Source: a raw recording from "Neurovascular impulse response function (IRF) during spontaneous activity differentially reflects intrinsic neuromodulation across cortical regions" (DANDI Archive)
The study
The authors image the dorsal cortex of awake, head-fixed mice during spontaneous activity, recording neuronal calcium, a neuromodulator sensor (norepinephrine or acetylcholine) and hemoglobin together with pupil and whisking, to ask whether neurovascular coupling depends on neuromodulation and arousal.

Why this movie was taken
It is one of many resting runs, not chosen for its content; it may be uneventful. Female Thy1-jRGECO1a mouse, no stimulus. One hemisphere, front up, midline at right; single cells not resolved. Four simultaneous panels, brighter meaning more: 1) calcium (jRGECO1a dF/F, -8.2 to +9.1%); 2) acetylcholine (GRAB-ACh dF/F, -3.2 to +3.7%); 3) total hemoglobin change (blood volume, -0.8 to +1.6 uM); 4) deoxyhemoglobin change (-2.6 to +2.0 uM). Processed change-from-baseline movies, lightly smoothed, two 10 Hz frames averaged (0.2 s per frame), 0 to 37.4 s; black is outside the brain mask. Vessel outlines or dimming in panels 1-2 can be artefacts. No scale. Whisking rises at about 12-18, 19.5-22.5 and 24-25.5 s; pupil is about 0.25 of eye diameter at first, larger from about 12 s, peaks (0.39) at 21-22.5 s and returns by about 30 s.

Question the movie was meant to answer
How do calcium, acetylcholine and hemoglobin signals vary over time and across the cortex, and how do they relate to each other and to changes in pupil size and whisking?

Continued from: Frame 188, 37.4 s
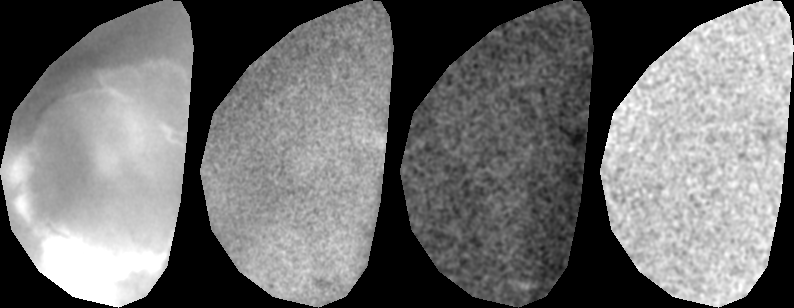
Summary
Pyramidal neurons fire in regional up and down states. Their activity, together with arousal-linked or systemic drive, changes vessel tone; extra inflow normally raises total hemoglobin and washes out deoxyhemoglobin. At rest, lateral then posterior bursts (0-0.6 s) preceded a blood-volume rise, and deoxyhemoglobin was lowest near 2.0 s. Local bursting continued with weaker inflow, and deoxyhemoglobin stayed high until 11.8 s, with smaller swings (peaks near 5.4, 9.2 and 11.0 s). With whisking and pupil dilation, deoxyhemoglobin fell (from 12.6 s), GRAB-ACh began to rise (by 13.0 s), calcium rose widely (13.4 s) and became nearly hemisphere-wide at 14.8 s, when GRAB-ACh approached its peak (14.8-15.4 s). The sensor stayed high to 18.6 s, with a second peak at 22.4 s. Blood flow probably swung across the whole hemisphere: deoxyhemoglobin was high at 19.4 s, low at 21.4 s, high near 24.2-24.8 s, low at 26.2 s, and high again by 29.0 s. As the pupil shrank, acetylcholine signal fell. Local coupling then showed clearly (29.8, 33.0 and 35.0 s), while deoxyhemoglobin kept cycling. A very strong posterior burst ended the run at 37.4 s, too late to see its vascular response.

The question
Partly. Calcium is regional and changes within fractions of a second. Locally, blood volume follows calcium by about 1-1.5 s: once the hemisphere average is removed, the two correlate best at that delay (r about 0.45). The hemisphere averages show no such relation (r near 0 at the same delay), so a shared component unrelated to mean firing dominates. This resembles the local and pupil-linked global components described in mouse visual cortex (PMC4922613). Deoxyhemoglobin is the most uniform and is lower during whisking, without a matching rise in average blood volume. Acetylcholine signal is broadest and highest during arousal (14.4-18.6, 22.4 s) and falls as the pupil shrinks. Its fast local changes, however, copy the calcium map without delay (5.4, 31.0, 37.4 s), and vessels and blood volume leave their mark too (26.2, 33.0 s). In another mouse of this dataset the sensor signal was about seven times larger and followed local calcium far less, so crosstalk into a weak sensor is likely here. After allowing for calcium-like and hemoglobin-like parts, a rise of about 1% remains in the first two whisking bouts, but less in the third, where the brief rise at 24.6 s accompanies a calcium burst. One arousal episode cannot establish that acetylcholine alters coupling; norepinephrine was not measured.

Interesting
1. Deoxyhemoglobin cycled across the hemisphere every 3-5 s after 19 s, continuing after whisking stopped, and smaller swings occurred before arousal. This could be vasomotion, although it is near or above the fast end of the usual 0.05-0.25 Hz range (PMC12361817), or a systemic rhythm. The swings are clear, but their spacing varies over few cycles. Longer runs with blood pressure, respiration and both hemispheres would separate these.

2. Anterolateral frontal cortex burst over a quieter central-lateral cortex at 5.4, 10.8, 18.6, 28.0 and 34.2 s. This could reflect antagonistic networks or a travelling slow wave. I am moderately confident of the motif, less of its cause. Lag maps over many runs, hemodynamic correction and paired electrode recordings could test it; silencing frontal cortex would test causality.

3. Posterior cortex went silent before synchronous reactivation at 1.4-1.8 and 36.4-37.4 s. Silence may let neurons recover excitability, producing rebound. Two examples make this tentative, and a burst also occurred without this deep silence (24.8 s). Relating silence duration to burst size over many events, then imposing brief optogenetic silence, would test it.

